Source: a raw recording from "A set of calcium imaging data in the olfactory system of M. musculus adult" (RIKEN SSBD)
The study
The collection holds in vivo two-photon GCaMP recordings from several stages of the adult mouse olfactory system, made to compare activity during nasal airflow and during odors at several dilutions.

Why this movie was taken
It is one trial of a concentration series that also includes benzaldehyde mixtures, other dilutions and blanks. The mouse is tracheotomized and artificially sniffed, one cycle per 0.6 s (inferred). GCaMP3 (brighter when calcium rises) is in olfactory bulb mitral/tufted cells, inferred to be dendrites in glomeruli. The odor is a mixture containing valeraldehyde, 1:2700 (read from the file label; proportions unknown). Stimulus times are not recorded; onset near 55 s is inferred from sampled trials of the series. Both panels show the same 509 x 24 µm strip. Top: fluorescence in gray. Bottom: dF/F against the mean of 48-53 s, blurred by 4 µm: black no change, red +30%, yellow +80%, white +150% or more, blue -25%, cyan -50%. There are 207 frames, 0.106 s apart, each the mean of 3 scans, covering 48.0-69.8 s of a 73 s recording. Motion and bleaching are not corrected, and detector offset is not subtracted.

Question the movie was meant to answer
Does fluorescence in the strip change around the presumed odor period, and if so when, where and in which direction?

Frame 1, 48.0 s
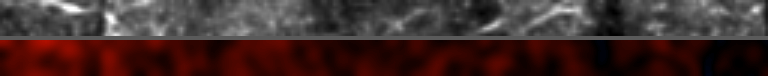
Mitral and tufted cells, the olfactory bulb's output neurons, are being filmed, probably where their apical dendrites branch into tufts inside glomeruli. Each glomerulus gathers axons of sensory neurons that express one odorant receptor type. Those axons release glutamate onto the tufts, while periglomerular and other local interneurons inhibit them, so an odor can raise calcium in some glomeruli and lower it in others. GCaMP3 reports that calcium, smoothed over a few hundred milliseconds. Because artificial sniffing fixes the airflow, the valeraldehyde-containing mixture, expected near 55 s, should test which tufts are excited or suppressed.

The network is now in its pre-odor state, active but modestly so. Fine-textured neuropil is crossed by bright processes, probably dendrites, and broken by dark gaps that could be vessels or borders between glomeruli. Calcium sits slightly above the baseline mean over most of the strip: about 12% in the tissue outside the bright upright process, 5-8% through the middle and only about 3% at the opposite end, with the brightest spots near 20%. This frame belongs to the baseline window, so the excess may be one phase of sniff-driven or spontaneous activity. Early bleaching or slight movement could also contribute, and one frame cannot separate them.

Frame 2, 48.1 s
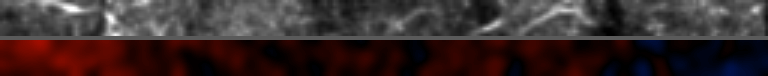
The tufts are still in their pre-odor state, but calcium is now uneven along the strip. In the tissue outside the bright upright process, fluorescence holds at about 12% above the baseline mean, while just inside that process it has already eased to about 6%. The middle slips patchily toward the mean, to about 3%, and the opposite end, beyond the dark gap, dips just below it, by about 2% on average and 6% at most. The processes keep their shape and place, so sideways movement is not the cause, though a slight focus shift remains possible.

Bleaching alone now looks a weaker explanation for the earlier excess, because it should not push one end below the baseline average so early while sparing the other. Separate glomeruli could be at different phases of the sniff-driven input, a guess that needs repetition every 0.6 s to support it. A dip this small may be partly noise and is not evidence of inhibition.

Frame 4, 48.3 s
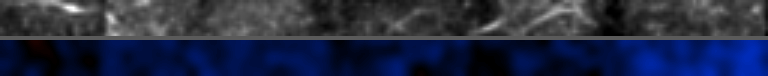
Calcium in the tufts is now falling together along the whole strip, so this looks like the downswing of a shared pre-odor fluctuation. Tissue outside the bright upright process, the last to decline, drops from about 12% above the baseline mean to 2% below it in 0.2 s. Everything from just inside that process through the middle crosses the mean about 0.1 s earlier and reaches 5-7% below, and the opposite end, already low, sinks to about 13% below. Because that end's dip kept deepening, it was not mainly noise, as I suggested earlier.

A pause in sniff-driven sensory input, with calcium then pumped out of the dendrites, would fit, and the lag could reflect different input timing among glomeruli. Yet the fall also spans tissue between the bright processes, so a small tilt or focus shift from pulsation may contribute even though the processes keep their layout. Bleaching cannot act this quickly. Falling below the mean need not be inhibition, since the mean averages peaks and troughs.

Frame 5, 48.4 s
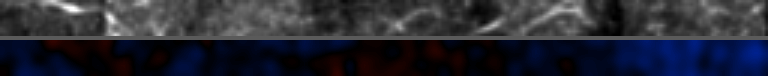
Calcium in the tufts has stopped falling and is edging back up, so the shared pre-odor dip was brief, about 0.1-0.2 s at its lowest. The middle of the strip and the tissue just inside the bright upright process each regain about 5%, reaching the baseline mean or just under it, while tissue outside that process has barely begun to turn. The opposite end also gains about 5%, but from a deeper trough, and so stays about 8% low.

A fresh volley of sniff-driven glutamate could lift calcium this way. Because the opposite end climbs as fast as the middle, its remaining deficit reflects a larger or later swing and not a failure to recover, which leaves a timing difference between glomeruli possible. The rebound is small and spans tissue between the processes, so a slight focus shift with pulsation remains plausible. Repetition every 0.6 s would favor sniffing, though ventilation at a similar rate could mimic it.

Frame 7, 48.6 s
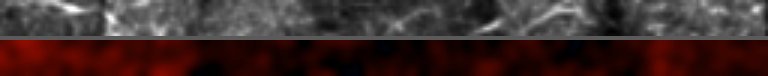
Calcium in the tufts has swung back above the baseline mean along nearly the whole strip, completing one down-and-up cycle about 0.6 s after the high opening frame. That matches the artificial sniff period, so rhythmic airflow driving sensory axons, and through them mitral/tufted dendrites, gains support, though one cycle proves little and pulsation or ventilation could still mimic it.

The rise came mostly within the first 0.1 s. The middle then eased back toward the mean, to about 3% above it, while tufts on both sides of the bright upright process kept climbing to about 9-11%. The opposite end swung furthest, from 8% below the mean to about 7% above, and from 13% below at its trough. Such a fast, strip-wide rise, including tissue between processes, is still hard to separate from a small focus shift. Odor is not expected yet.

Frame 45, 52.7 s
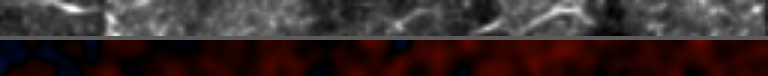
The tufts are still in their pre-odor state, and their calcium still swings around the baseline mean with no sustained rise or loss, only slow drifts of a few percent. From 52.0 to 52.7 s it climbs from a trough to a peak near 52.2 s, falls to a second trough at 52.4-52.6 s and is rising again. The rhythm has now recurred through many cycles with a period of about 0.6 s, moving each compartment 5-8% either side of its mean, so sniff-driven input is better supported. Airflow alone drives sensory axons in about half of glomeruli in similar preparations [PMC13116878].

Tissue outside the bright upright process runs slightly late, 0.03-0.05 s behind the middle, as does the compartment beyond the gap, whereas tissue just inside that process keeps time with the rest. Glomeruli probably receive input at slightly different phases, though a travelling pulsation could mimic it.

The largest peak, about 15%, now lies around the arched process and beyond the dark gap, whereas the outer tissue was strongest at the start. Swing size therefore varies between cycles, and any odor response must exceed it. The structures do not shift sideways with the rhythm, but rhythmic focus change remains possible.

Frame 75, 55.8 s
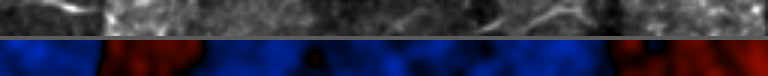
The tufts have left their shared pre-odor state: most of the strip now holds less calcium than before, while two compartments are spared. From a normal trough at 54.9 s, the upswing due near 55.2 s appears just inside the upright process and beyond the gap but fails elsewhere. Within a cycle, tissue outside that process, the middle and tissue around the arched process average about 9-14% below the baseline mean, and their sniff rhythm shrinks to about a third. The neuropil 75-125 µm inside the upright process sinks deepest, to about 20% below at 55.5 s, and is already easing. The spared compartments keep their usual swing, from about 6% below to 9% above, so excitation there is not established.

The timing fits odor onset near 55 s. A blank trial of the same region keeps its full rhythm throughout, so this loss is more than ordinary fluctuation. Odor may be reducing the sensory drive that airflow normally provides, or local interneurons may be suppressing the tufts. In other mice, suppressive calcium responses in these cells nearly always came with reduced glutamate input [PMC8059884], so inhibition need not be the cause. The sharp borders argue against bleaching or uniform defocus, but a tilt could contribute. The upright process separates two differently behaving territories.

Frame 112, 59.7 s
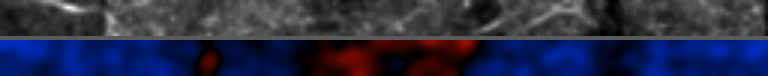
Suppression has lifted from part of the strip without a simple return to the pre-odor state. Tissue around the arched process sank furthest, averaging about 18% below the baseline mean from 56 to 58 s with only a faint sniff rhythm, and is now swinging between about 3% and 12% below. The middle crept up from about 10% below, and over the present cycle it and the neuropil from about 60 µm inside the upright process swing around the mean, with patches 10-15% above it. Tissue outside the upright process stays about 6-12% low. The two spared compartments have slipped gradually, so they barely reach the mean at their peaks and sink about 10% below it at their troughs.

Bleaching alone cannot raise some territories while lowering others. Waning inhibition, or recovering sensory drive, would fit the middle. The slow slide of the spared tufts is no larger than drifts seen in a blank trial, so adaptation or delayed inhibition there is only a guess. Whether odor is still present is unknown.

The two spared compartments keep nearly their full rhythm and peak together, 0.1-0.3 s before the neuropil and the middle, which had kept time with the inner compartment before. Altered excitation or inhibition within each sniff could delay those tufts. Slow focal drift could contribute to the changed levels but not readily to this timing.

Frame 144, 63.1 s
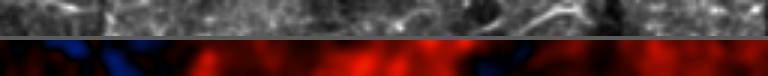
Part of the previously suppressed tissue has gone beyond recovery into high calcium, and has already begun to decline. Middle tufts, up to the round dark gap beside the arched process, started upward near 60.8 s and peaked at 61.8-62.4 s, averaging 42-45% above the baseline mean with spots above 60%. They now hold at about 19-29%. A branch point in the middle brightens in place. The narrow patch about 65 µm inside the upright process followed the same course to about 30%, and the neuropil between rose less. From 61.5 to 61.8 s the rest of the strip also stepped up: tissue outside the upright process and around the arched process regained its rhythm near the mean, and the far compartment climbed to peaks above 20%.

Such a coordinated change, about 6 s after the suppression began, is best explained by odor ending. In other odor trials of this series, compartments excited from about 55.3 s fall at 61-61.5 s, just as the middle overshoots. Mitral and tufted dendrites suppressed by a 5 s odor can likewise rebound after it ends, possibly through release from inhibition [PMC13066794]. Delayed excitatory input remains possible, since stimulus times are not recorded. Waning inhibition alone does not explain the overshoot, and the sharp border argues against focal drift as the main cause.

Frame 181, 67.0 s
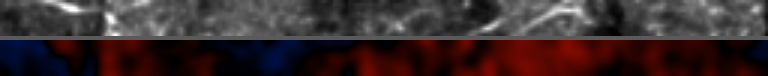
The tufts' late calcium elevation is subsiding, and most of the strip is returning to its airflow-driven rhythm. The decline was staggered. The middle faded steadily, to swing now between about 2% and 14% above baseline, whereas tissue around the arched process went on climbing, peaked near 64.8 s about 23% above the mean and overtook the middle. The arched territory therefore had its own, slower overshoot after suppression. The far compartment, which reached about 25% at 63.6 s, has also sunk back. Both again cycle close to the mean, with a shared trough near 66.8-66.9 s and a renewed rise at 67.0 s.

Recovery is uneven: neuropil between the patch about 65 µm inside the upright process and the middle has fallen from modest excess to mostly below the mean, reaching about 10% below, while the patch itself stays near it.

Waning rebound or delayed excitation, followed by calcium clearance, would fit the middle and the arched territory, and their different timing suggests separate glomeruli. The neuropil's small deficit could reflect renewed inhibition, but the same neuropil sinks as far in a blank trial, so bleaching or focal drift could account for it.

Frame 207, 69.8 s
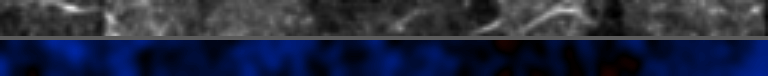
The tufts' late calcium elevation is now gone, and the airflow-driven rhythm dominates again. Middle tufts, about 19-29% above baseline at 63 s, now stay within about 6% of the mean throughout a sniff cycle. The strip-wide low at 69.8 s is therefore the cycle's trough, much like the one at 69.2-69.3 s, and not new suppression. Clearance of calcium after delayed or rebound excitation faded would explain the middle's return.

Tissue around the arched process swings most, from about 8% below the mean to 15% above it at 69.5-69.6 s, and falls late. It probably has strong airflow input, although focus change could exaggerate the swing. Tissue outside the upright process peaks at 69.6 s.

Neuropil between the 65 µm patch and the middle reaches about 11% below the mean but regains it at the peak, with its rhythm intact. This argues against renewed inhibition there; slow drift or bleaching, seen in this neuropil without odor, would explain a remaining deficit of about 5%.

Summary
Mitral/tufted dendrites collect glutamate from sensory axons in glomeruli, while local interneurons restrain them. GCaMP3 reports the resulting calcium. Before odor, calcium cycled about every 0.6 s by 5-8% either side of the mean, matching artificial sniffing, though pulsation or ventilation could contribute. From about 54.9 s most of the strip lost its upswing and averaged 9-14% below baseline, with the neuropil between the 65 µm patch and the middle reaching about 20% at 55.5 s and the arched territory about 18% at 56-58 s. Compartments just inside the upright process and beyond the gap kept their rhythm. The middle returned near baseline by about 59.5 s, rose from about 60.8 s and peaked at 61.8-62.4 s, averaging 42-45% above baseline. The arched territory recovered near 61.7 s and overshot later, about 64.8 s. By 67-69.8 s the rhythm dominated again. These percentages understate the true changes because detector offset remains in the baseline. Suppression followed by an odor-off rebound fits best, but the movie cannot identify the cause.

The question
Largely answered. Fluorescence changes in both directions: a decrease from about 54.9 s, close to presumed onset, in all but two compartments, then an increase from about 60.8 s, strongest in the middle and the 65 µm patch, that fades over several seconds. Three other odor trials, of valeraldehyde or benzaldehyde mixtures, repeat the decrease in the middle and arched territories and the later rise in the middle at the same times; a blank shows slow drifts but neither event. The odor trials thus make an odor-locked response likely. Stimulus times, motion correction and repeats of this dilution are still lacking. The low in tissue outside the upright process did not recur in the other trials, and the slow dip of the spared compartments is no larger than blank drift.

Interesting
1. The middle tufts are suppressed, then overshoot. In other odor trials, compartments excited from about 55.3 s fall at 61-61.5 s, which suggests that odor ends around then and the overshoot is an odor-off response. Mitral/tufted dendrites elsewhere show such inverted responses after odor [PMC13066794]. Post-inhibitory rebound or slow excitation could produce it. Varying odor duration with a recorded valve signal would test offset; blocking GABA receptors would test rebound.

2. The sniff rhythm falls to about a third in the middle, arched and outer territories during suppression, and the surviving peaks in the neuropil and middle come about 0.1-0.25 s later than in the spared compartments, which keep nearly full swings. I am fairly confident of the loss, because a blank keeps its rhythm, and less sure of the middle's delay, because its swings are tiny. Reduced sensory drive or inhibition could explain both; suppressed calcium usually accompanies reduced glutamate [PMC8059884]. Imaging sensory axons in the same glomeruli would separate them.

3. Neighboring territories differ sharply in sign and timing. The two spared compartments are also those excited in the stronger valeraldehyde trial and in the benzaldehyde trials, so this dilution may sit near their threshold. They may be separate glomeruli with different receptor input. I am fairly confident of the borders, less of their identity. Single-odor trials, anatomical stacks and a calcium-insensitive reference for focus would test this.

